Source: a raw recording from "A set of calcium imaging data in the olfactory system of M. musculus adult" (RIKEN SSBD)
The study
In vivo two-photon GCaMP imaging of the adult mouse olfactory system (sensory neurons, their axon terminals, and mitral/tufted cells), comparing activity during nasal airflow and during odors at several dilutions.

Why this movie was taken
It is one of many trials in a series pairing two odors (benzaldehyde, valeraldehyde) with continuous or periodic airflow; several files share the same caption. Here: olfactory bulb, mitral/tufted cells (dendrites in glomeruli, inferred), GCaMP variant not recorded; benzaldehyde 1:100 with continuous airflow instead of sniff pulses (both inferred from file labels; the odor itself may be pulsed). Both panels show the same 509 x 24 µm strip, 0.66 µm per pixel. Top: fluorescence in gray. Bottom: dF/F against the mean of 47-52 s, 4 µm blur: black no change, red +30%, yellow +80%, white +150% or more, blue -25%, cyan -50%. 207 frames, 0.106 s apart, each the mean of 3 scans, covering 47.0-68.8 s of a 76 s recording. Stimulus times are not recorded; odor onset at about 54 s is inferred from other trials' signals. No motion or bleaching correction; a thin single strip shows only parts of structures. The trial may be uneventful.

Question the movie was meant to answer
Does mitral/tufted calcium signal change around odor delivery under continuous airflow, and if so where, when and in which direction?

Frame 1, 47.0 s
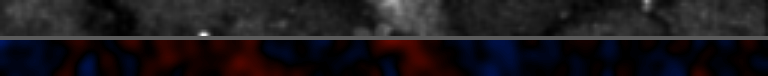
Mitral and tufted cells, the output neurons of the olfactory bulb, are at rest or in ongoing activity here, about 7 s before the inferred odor onset. Each usually sends one apical dendrite into a glomerulus, where its tuft receives glutamate from sensory axons that share one odorant receptor. Firing and synaptic input admit calcium, which GCaMP reports with a lag, while periglomerular, short-axon and granule cells supply inhibition, so an odor can raise calcium in some glomeruli and lower it in others. In other work, olfactory sensory neurons also respond to airflow pressure. Steady flow removes the sniff rhythm and may leave a tonic drive that benzaldehyde could add to or suppress.

The strip, about half a millimetre long, probably crosses several glomeruli. Its brightest diffuse patch, near the middle, may be a densely labelled or more active tuft; the compact bright spots could be dendrites or small cell bodies, and the dark gaps vessels or unlabelled tissue. Calcium departs only weakly from baseline, with modest rises in the bright patch and part of the neuropil beside it, and slight dips elsewhere, including the neuropil in the close-up. These patches could be spontaneous fluctuation, noise or slight tissue movement, so no organized response is evident yet.

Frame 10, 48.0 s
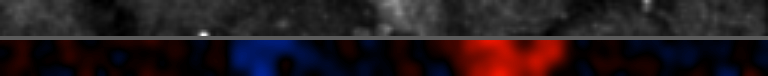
Two glomerulus-sized groups of mitral/tufted dendrites are active at different times, well before the inferred odor onset. In the neuropil on one side of the bright central patch, calcium rises about 10–15% by 47.2 s, fades by 47.4 s and then sits slightly below baseline. On the other side, a roughly 70 µm domain starts slightly low, begins to rise only after 47.8 s and averages about +20% at 48.0 s, up to +30% in places, while the bright patch barely changes. Because the baseline average includes such episodes, the dips may simply be quiet periods rather than inhibition.

The later domain rises as a unit with fairly sharp borders, as expected if sister cells share one glomerulus. In other work, glutamate spillover, gap junctions and bursting external tufted cells synchronize such cells; here, spontaneous bursts or airflow-driven input could be the trigger. Tissue landmarks stay put and the groups are out of step, so movement or noise, suggested earlier, is now a less likely explanation for these two changes.

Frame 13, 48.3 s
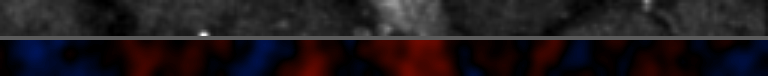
The active mitral/tufted domain ends its calcium episode: its signal falls from about +20% at 48.0 s to near baseline by 48.3 s, losing roughly a third of its height with each tenth of a second. The whole domain fades together, so its dendrites probably stopped a shared burst at or just after the peak. A smooth fall with a time constant near 0.2 s is about what pumps, exchangers, buffers and GCaMP decay would give on their own. Feedback inhibition from periglomerular cells could have ended the burst, but the calcium signal alone cannot show that.

As this domain quiets, the bright tuft beside it edges up to about +10% at 48.3 s. That is close to its ordinary fluctuation, which reached +8% at 47.1 s, so it is weak evidence for a separate burst and no evidence for a signal handed from one glomerulus to the next. On the far side of the tuft, the low domain stays slightly below baseline but narrows. Other patches are too weak and changeable to interpret. This is still pre-odor activity.

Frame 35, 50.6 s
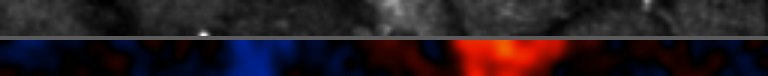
The mitral/tufted dendrites of the roughly 70 µm domain that was active at 48.0 s fire a second, stronger burst, still about 3 s before the inferred odor onset. They stay slightly below baseline from 48.7 to 50.4 s, then gain calcium within 0.2 s, averaging nearly +30% at 50.6 s and reaching about +40–45% in the centre. The whole domain lights up within sharp borders, and fine dendritic texture brightens in the fluorescence, as expected if sister cells sharing one glomerulus recruit each other. External tufted bursting or airflow-driven sensory input could be the trigger. Because this burst falls in the baseline window, it makes the preceding quiet look like a dip, so inhibition need not be invoked.

The bright neighbouring tuft is mildly raised around 49.0–49.4 s, dips to about −10% near 50.3 s and returns only to near baseline during the burst. The far domain has a short rise of its own at 48.5 s, about +12%, and is then mostly low. The burst thus stays local, and without a strong answering rise in the tuft, lateral hand-off looks less likely.

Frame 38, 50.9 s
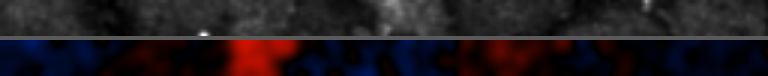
The mitral/tufted dendrites of the low domain on the far side of the bright tuft now fire their own burst, while the first domain's burst ends. The far domain, about 40 µm wide, climbs from about −10% at 50.6 s to just under baseline at 50.7 s, averages about +20% by 50.8 s and holds there at 50.9 s. It fills within sharp borders, again suggesting sister cells recruited together in one glomerulus. Since this burst lies in the baseline window, the earlier low signal probably marks quiet between bursts.

The first domain stays near its peak through 50.7 s, then drops quickly to roughly +5% by 50.9 s. Its centre fades last, perhaps because calcium rose highest there.

The far domain starts as the first begins to fade, and the tuft between them stays near baseline, so no wave crosses the tissue. This far domain led at 47–48 s but lags now, favouring independent bursts over a fixed relay, though long-range inhibition is not excluded. The inferred odor onset is still about 3 s away.

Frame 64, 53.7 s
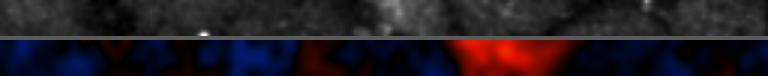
The two mitral/tufted domains on either side of the bright tuft keep bursting independently, just before the inferred odor onset. The roughly 70 µm domain, slightly low at 51.3 and 51.9 s, averages about +20% at 52.3 s, with parts near +30–40%, and is back at baseline by 52.7 s. A patchy rise of about 10% at 53.2 s precedes another burst of the earlier size, filling the domain, at 53.7 s. The far domain goes quiet by 51.3 s, reaches about +15–20% at 51.8–51.9 s and about +10% at 53.3 s, then falls below baseline at 53.7 s.

The domains often take turns, which could reflect inhibition between glomeruli, but both are quiet at 51.3 s and both partly active at 53.2 s, so strict alternation does not hold. The bursts come at uneven intervals, about 0.6 to 2.7 s apart in the 70 µm domain, so no regular sniff-like rhythm drives them under this steady airflow. The tuft between them only fluctuates weakly.

The latest burst resembles those at 50.6 and 52.3 s, so it need not be an odor response, although the onset time is uncertain. Any odor effect must stand out from this bursting, perhaps as a longer rise or a lost rhythm.

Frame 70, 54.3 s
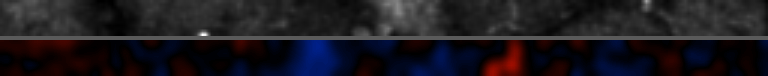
A single mitral or tufted cell probably fires on its own here, just after its glomerular neighbours stop their shared burst. The roughly 70 µm domain loses calcium from about +20% at 53.7 s to around +5% at 54.0 s. Then a thin, bent process within it brightens within one frame, reaching about +40–60% at 54.1 s, and fades to about +25% by 54.3 s, while the neuropil around it stays near baseline. Fixed landmarks argue against tissue movement. The abrupt rise and slower decay suit a spike or short spike burst invading one dendrite, with GCaMP decay shaping the fall. This shows that one cell can be active without its glomerular group.

Beyond the tuft, the low far domain recovers to baseline by 54.3 s, as an adjacent patch nearer the tuft drops to about −10%. This could be inhibition or the quiet after activity.

The solitary event coincides with the inferred odor onset, but no lasting glomerular response has appeared, so it may be spontaneous.

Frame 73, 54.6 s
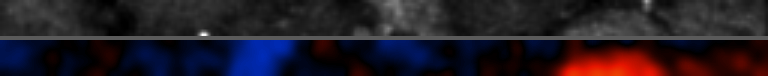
A mitral/tufted domain that earlier notes did not single out abruptly becomes active, giving the first good candidate for a benzaldehyde response. Lying beyond the domain of the solitary process, its dome-shaped neuropil stays near baseline through 54.5 s, then reaches about +20–30% within one frame, at 54.6 s, and up to +40% at its hottest. Raw fluorescence brightens up to the dark curved rim, probably the glomerulus's edge, so many sister dendrites were probably recruited together by shared sensory input, perhaps amplified by external tufted cells. The neuropil past the rim gains only about 5%.

The timing suits the inferred onset, and this glomerulus had been silent, varying by only about 2% through the whole pre-odor period, so an odor is more likely than a spontaneous burst; persistence would settle it.

Beyond the tuft, the far domain falls in steps to about −15%, starting by 54.4 s, before the new rise. Inhibition could be building, but this domain is also low between bursts. The solitary process is below +10% by 54.5 s, consistent with one brief event.

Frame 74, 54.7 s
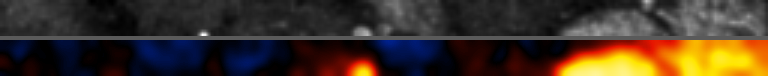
Benzaldehyde has now very probably reached the receptors feeding this region: two neighbouring mitral/tufted domains respond within about 0.1 s of each other. The dome-shaped glomerulus more than triples its rise, to about +90% in its core and over +100% at its hottest, well above the +20–30% averaged by earlier bursts. The neuropil past its rim, barely active a frame ago, jumps to about +70%, and fine dendritic texture appears there in the raw fluorescence. A weaker band still separates them along the dark rim, suggesting two glomeruli rather than one spreading response. The dome's slight lead could reflect stronger or earlier sensory input; spread between them is possible but not required.

A compact, roughly 10 µm profile beside the bright tuft also rises to about +80%, while the tuft itself stays slightly low. It is probably a tufted cell body or a thick dendrite, perhaps serving a glomerulus outside the strip.

The far domain recovers to only a shallow dip, weakening the suggestion that inhibition was building there.

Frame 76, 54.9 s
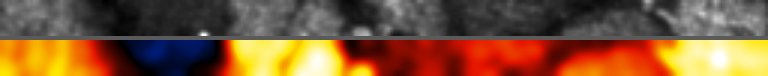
The response to benzaldehyde, still inferred, spreads to more glomeruli, each with its own timing. Between the compact profile and the outer low region, mitral/tufted dendrites over about 75 µm go from near baseline to +40–50% at 54.8 s and about +100–120% at 54.9 s, and their texture brightens in raw fluorescence. A weaker seam divides them, perhaps marking two glomeruli. At that end of the strip, another domain follows, reaching about +60%. Fixed landmarks argue against movement, and such broad recruitment makes a chance burst unlikely.

Activation skips a roughly 60 µm region between these groups, which stays within about 5% of baseline, so the response is not a wave. It is silent rather than clearly suppressed, so a longer sensory latency explains it as well as inhibition. In other work, glomeruli driven by the same odorant receive glutamate with different onset latencies (PMC8059884).

The early-responding dome falls to about +40% as the neuropil past its rim climbs to about +120%. Its cells may have ended a burst, met feedback inhibition, or received only a brief pulse of input. The bright tuft and the 70 µm domain rise modestly, to about +20% and +30%; for the tuft this is already its largest rise so far.

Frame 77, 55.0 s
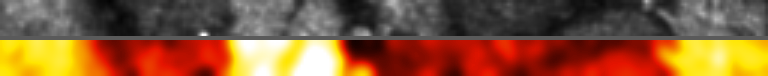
The region that activation had skipped now joins in, so mitral/tufted dendrites across nearly the whole strip are above baseline. Its roughly 60 µm of neuropil goes from about −5% to +25–30% within one frame, about 0.4 s after the dome began to rise. Scattered light from its neighbours is a poor explanation, because it stayed at baseline at 54.9 s while they were already strongly active. Weaker or slower sensory input could delay it; the slight dip beforehand is too small to show inhibition. Its rise is no larger than a spontaneous burst, however, so only persistence would mark it as an odor response.

The adjoining pair of domains climbs further, to about +125% and +145%, and the domain at that end reaches about +80%. The tuft holds its rise near +20%. The dome keeps declining, to roughly +30%, and the neuropil past its rim slips to about +90%. The early responders are therefore already past their peaks while later ones still gain calcium. A short pulse of input reaching each glomerulus with its own delay would give this pattern, as would local adaptation or feedback inhibition.

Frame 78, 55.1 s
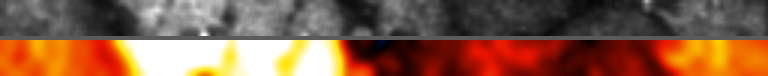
The last of the skipped glomerular regions now gives one of the strongest responses in the strip. Its mitral/tufted dendrites go from about +27% to +180% within one frame, about 0.5 s after the dome began to rise. Raw fluorescence at least doubles throughout the neuropil, while small dark gaps stay in place, ruling out movement as the main cause. This size far exceeds the spontaneous bursts, so the weak-input explanation offered at 55.0 s now looks wrong: this region is late but strongly driven. A longer latency in its sensory input is the simplest cause, with synchronized bursting of sister cells making the rise abrupt; brief inhibition that was overcome remains possible.

The adjoining pair stays near +150%. Meanwhile, the domain at that end drops to about +50%, the neuropil past the dome's rim to about +55%, and the dome to about +15%. Activity thus shifts between glomeruli within half a second, even though airflow is meant to be continuous, which hints that the odor arrives as a short pulse. The bright tuft joins only weakly and is already falling back, from about +18% to +10%.

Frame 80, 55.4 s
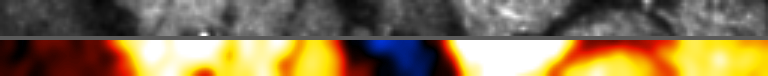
Benzaldehyde, still inferred, now strongly drives the mitral/tufted dendrites of the roughly 70 µm domain that burst before the odor. They jump from about +25% to +120% within one frame, at 55.3 s, and to about +190% by 55.4 s, far above their earlier bursts of +20–30% on average. Bright dendritic texture appears within its fixed borders, so this is probably shared recruitment of sister cells. This domain is the last to begin, more than 0.6 s after the dome.

The neighbouring tuft swings from about +18% at 55.0 s to −4% and then −8%. It was therefore excited briefly and is now turning downward, though this dip is still within its pre-odor range.

The dome and the neuropil past its rim fire again together, each jumping to about +90% at 55.4 s, roughly 0.7 s after their first rises. Their earlier decline was therefore not lasting adaptation. A second pulse of odor would explain this most simply; renewed bursting or residual breathing-related input is possible. The domain at the opposite end sinks to near baseline, while the late region and its adjoining pair are falling but still at about +80–140%.

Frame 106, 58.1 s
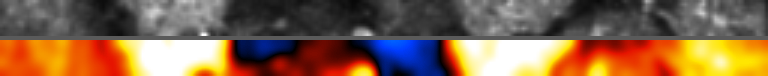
Benzaldehyde, still inferred, now drives most of these glomeruli in a regular beat, about one calcium pulse every 0.6 s, each glomerulus at its own phase. Relative to the dome, mitral/tufted calcium peaks about 0.06 s later past its rim, 0.14 s later in the compact profile, 0.2 s later in the end domain, 0.35 s later in the late region and 0.46 s later in the 70 µm domain, close to their order of first response. The order holds through every pulse, which favours fixed glomerular latencies over a chance sequence. No such beat existed before the odor, so pulsed odor delivery is more likely than residual breathing. In other work, glomeruli driven by one odorant receive inhalation-linked glutamate with different latencies (PMC8059884).

The glomeruli differ in depth. The end domain swings between baseline and about +65%, the late region between about +55% and +190–210%, and the 70 µm domain grows from a +190% peak to over +300%, with troughs above +100%, so its calcium never clears between pulses.

The adjoining pair responds mainly at onset: it falls to about +50–60% by 55.8 s and is near baseline by 58.1 s apart from small rises near 57 s. Adaptation or feedback inhibition could end it. The tuft settles near −20%, deepest at about −30% on the side facing the compact profile. In other work such suppression usually accompanies reduced glutamate input (PMC8059884), so lost sensory drive competes with inhibition.

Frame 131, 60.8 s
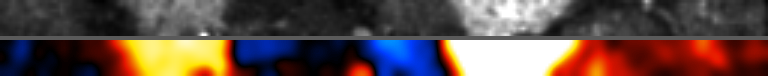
Benzaldehyde-driven mitral/tufted activity keeps repeating every 0.6 s, with each glomerulus peaking at the same phase as before. The dome and the neuropil past its rim lead, the compact profile and the end domain follow within 0.2 s, the late region peaks about 0.35 s after the dome and the 70 µm domain about 0.46 s after it. By 60.7 s the strip has produced ten such pulses since 54.6 s. A shared pulsed drive, most likely the odor, sets the beat, while sensory latency and local circuits set each phase. Timing within the cycle, as well as the set of active glomeruli, could therefore tell the brain which odor is present.

The pulses hardly change in size: the dome returns to about +105–110%, the neuropil past its rim to +135–145%, the end domain to +55–65% and the 70 µm domain to about +300%, while the late region slips only slightly, to about +160–180%. There is thus little adaptation over the pulse train, except in the adjoining pair, which stays near baseline.

Troughs differ in depth: the end domain empties each time, the late region falls to about +55%, and the 70 µm domain stays above +130%. The tuft averages about −17 to −20% with a ripple of only a few percent, so its suppression is mostly tonic. Persistent inhibition fits, but lost sensory drive is not excluded.

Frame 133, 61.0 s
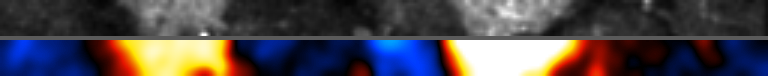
The pulse train misses a beat, so the shared drive to the mitral/tufted population has probably stopped. The dome was due to peak again near 60.85 s but falls from about +23% to +6% by 61.0 s, the neuropil past its rim goes from +20% to slightly below baseline, and the compact profile drops from about +35% to +12%. The end domain sinks from −2% to −13%, below its usual trough. Loss of pulsed odor input explains this best; feedback inhibition may deepen the fall.

The strongest, latest responders do not empty at once. The late region gains slightly, from about +100% to +115%, and the 70 µm domain falls from about +300% to +200%, still above its earlier troughs. General dimming is therefore unlikely. Late odor clearing, slower calcium removal after heavy firing, or firing sustained within the glomerulus could hold them up.

Within the fading neuropil, a narrow strip in the dome stays at +30–50%. It is probably an individual dendrite still holding more calcium than its neighbours. The tuft remains about 20% low.

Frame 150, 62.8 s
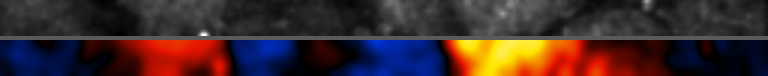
The benzaldehyde drive has very probably ended, and the glomeruli separate into those that undershoot and those that keep firing. The end domain dips to about −16% at 61.1–61.2 s, and the neuropil past the dome's rim and the compact profile to about −12% near 61.4 s; the first two recover over the next second or so, while the compact profile stays low. Lingering inhibition or a brief loss of airflow-driven input could cause this.

The 70 µm domain does the opposite: it rebounds to about +285% at 61.2 s and +220% at 61.7 s, with a smaller ripple near 62.2 s, before falling to about +75% by 62.8 s. These after-bursts come about 0.5 s apart, a little faster than the pulse train, while the early-responding glomeruli are silent. The mitral/tufted cells and external tufted cells of this glomerulus may therefore sustain the beat themselves for a few cycles, though weak odor pulses that only its most strongly driven receptors detect are not excluded.

The late region falls to about +65% by 61.3 s and +30% by 61.8 s, then declines slowly to about +25%. GCaMP decay alone would not explain so slow a tail, so some firing probably persists.

The tuft stays about 15–20% low, so its suppression outlasts the strong drive. The dome keeps a weak signal of about +10–15%, strongest in its narrow dendrite-like strip and a second small spot.

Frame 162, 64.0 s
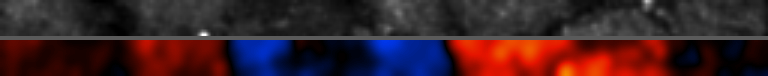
The mitral/tufted network winds down unevenly, probably after benzaldehyde's drive has ended, while weaker activity returns in other glomeruli. The 70 µm domain falls from about +75% to +30% by 63.6 s, with a small shoulder near 63.2 s, and briefly regains about +45% just before 64.0 s. The late region slips from about +25% to +15%. Such slow, interrupted declines suggest sparser firing, perhaps sustained by lingering odor or recurrent excitation, rather than GCaMP decay alone, since single bursts before the odor faded with a time constant near 0.2 s.

Meanwhile the end domain, which had already climbed out of its undershoot, crosses baseline to about +5%, perhaps released from inhibition or regaining airflow-driven input. The dome rises from about +15% to +20–25%, with hotter spots of +40–50% beside the 70 µm domain that are probably individual dendrites.

The tuft does not recover further and wavers between about −12% and −19%. The outer half of the adjoining pair also sits near −10 to −15%. Inhibition or lost tonic drive could explain both; bleaching may contribute, but the rises elsewhere argue against uniform dimming.

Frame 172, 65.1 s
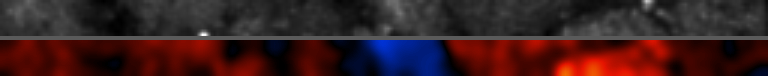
The outer half of the adjoining pair of mitral/tufted domains becomes briefly active again, while the strongest benzaldehyde responders keep fading. It recovers only partly by 64.4 s and sinks again to about −18% at 64.9 s. It then averages about +5% at 65.1 s, with parts near +15%, its texture brightening in raw fluorescence, and the inner half rises to a similar level. The jump resembles the start of a weak shared burst, perhaps from airflow-driven input or external tufted cells, and is no larger than this domain's pre-odor bursts. Bleaching is therefore a poor explanation for this patch's low signal, which may have been quiet between bursts or inhibition that has just lifted.

The tuft stays about 11–16% low, so its neighbours' recovery does not release it.

The 70 µm domain dips to about +20% at 64.3 s, rebounds to about +35% near 64.5 s, then declines to about +13%, suggesting intermittent firing that is dying out. The late region fades to about +12%. The dome keeps fixed spots near +40%, probably individual dendrites that remain active longer than most of their glomerulus.

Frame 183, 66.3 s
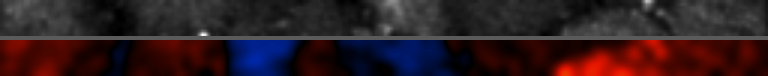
The weak activity in the outer half of the adjoining pair proves brief: its mitral/tufted dendrites lose their small rise at once, hover just below baseline until 65.7 s, then sink to about −13% by 66.0–66.1 s, where they remain at 66.3 s. The 65.1 s jump was therefore not a lasting recovery. Short, weak bursts separated by quiet fit this pattern, as does inhibition that lifts and returns. The inner half only flickers around baseline, so the two halves again behave like separate glomeruli.

The 70 µm domain fades from about +13% to +5%, its strong benzaldehyde response nearly over. The dome instead stays near +20% on average and +30–45% in the same fixed spots, so some of its dendrites probably keep firing, since GCaMP decay alone would not hold a plateau for over a second.

The tuft lifts from about −13% to −5% at 65.2–65.3 s, drops back to −14% and ends near −10%. Its suppression is slowly easing, by fluctuations rather than in one step.

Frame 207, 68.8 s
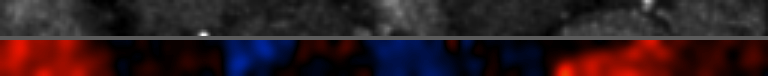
The mitral/tufted network is returning to local, glomerulus-by-glomerulus activity, with traces of the inferred benzaldehyde response left behind. The 70 µm domain and the late region settle at baseline, so the strongest responses are over.

The two halves of the adjoining pair burst separately again: the inner half reaches about +19% at 66.9 s while the outer half is low, and the outer half, after about −14% at 67.1 s, reaches +14% at 68.1 s and sinks again. The outer half is the far domain that burst before the odor, so weak spontaneous or airflow-driven bursting has probably resumed. The tuft rises near −3% at 67.4 s and just above baseline at 68.0 s, and ends only about 7% low. Its low signal is therefore mostly recovered and not simply bleaching; inhibition may have lapsed, or excitatory drive returned.

The end domain drifts up from about +10% to +20% by 68.0 s and stays there, while the dome holds about +20%, with spots of +30–40%. Fixed landmarks and dendritic texture make focus drift a weak explanation, and a repeat trial leaves the same pattern of raised spots, so a lasting after-effect in these glomeruli is more likely. Whether it reflects firing or slow calcium clearance is unclear. Recovery thus remains incomplete and glomerulus-specific.

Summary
Mitral and tufted cells receive odor input through dendritic tufts in glomeruli, while local interneurons shape their firing. Calcium reports this activity with a lag. From 47 to 53.7 s, two domains burst largely independently, by about +10–30% on average, each filling fixed borders, as expected if sister cells recruit one another. From 54.6 s, near the inferred benzaldehyde onset, a dome-shaped glomerulus rose first. Others followed over about 0.7 s, skipping one region that then responded strongly at 55.1 s, so this was not a simple travelling wave. Most glomeruli then repeated ten calcium pulses, 0.6 s apart, until about 60.7 s, each at a fixed delay after the dome. An adjoining pair responded mainly at onset, and the bright tuft, after a brief rise, was suppressed by about 20%. The next pulse failed to appear near 60.9 s. Several glomeruli undershot, while the 70 µm domain fired after-bursts and faded over about 4 s. By 68.8 s the strongest responders were at baseline, the tuft was only about 7% low, and the dome and end domain were still raised by about 20%.

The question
Largely yes. Mitral/tufted calcium changes around the inferred odor onset, in both directions. Increases begin at 54.6–54.7 s, cover most of the strip by 55.0 s and reach about +60% in the end domain, +110–145% in the dome and past its rim, +200% in the late region and +300% in the 70 µm domain. The tuft rises to +18% at 55.0 s, then stays about 20% low until 61–62 s. Steady airflow alone shows no 0.6 s beat, so the beat probably comes from pulsed odor. A repeat trial with the same label shows the same sequence and delays, about 1.1 s later. With valeraldehyde, the late region, compact profile and end domain respond little, and the 70 µm domain only briefly, so these responses depend on the odor. Stimulus times are not recorded, and calcium alone does not establish synaptic inhibition.

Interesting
1. Pre-odor bursts fill single domains independently (50.6, 50.9, 53.7 s). Sister cells may synchronize through external tufted cells, gap junctions or glutamate spillover. The bursts are clear; their cause is uncertain. Stopping airflow and blocking glutamate receptors or gap junctions would separate sensory from intrinsic drive.

2. Each glomerulus keeps its place in the 0.6 s cycle, from the dome to the late region (0.35 s later) and the 70 µm domain (0.46 s later). The delays are clear and repeat in a second trial. Sensory latency probably sets much of the order, as in other work (PMC8059884), but local inhibition could add to it. Imaging sensory terminals together with mitral/tufted dendrites, with GABA receptor block, would test this.

3. The tuft's suppression outlasts the odor pulses by several seconds. In sister trials with pulsed airflow this patch follows each air pulse, so odor may reduce an airflow-driven input; in other work, suppressed mitral/tufted calcium usually goes with reduced glutamate input (PMC8059884). Inhibition is the alternative. The decrease is fairly certain, its mechanism is not. Glutamate imaging and interneuron silencing would help.

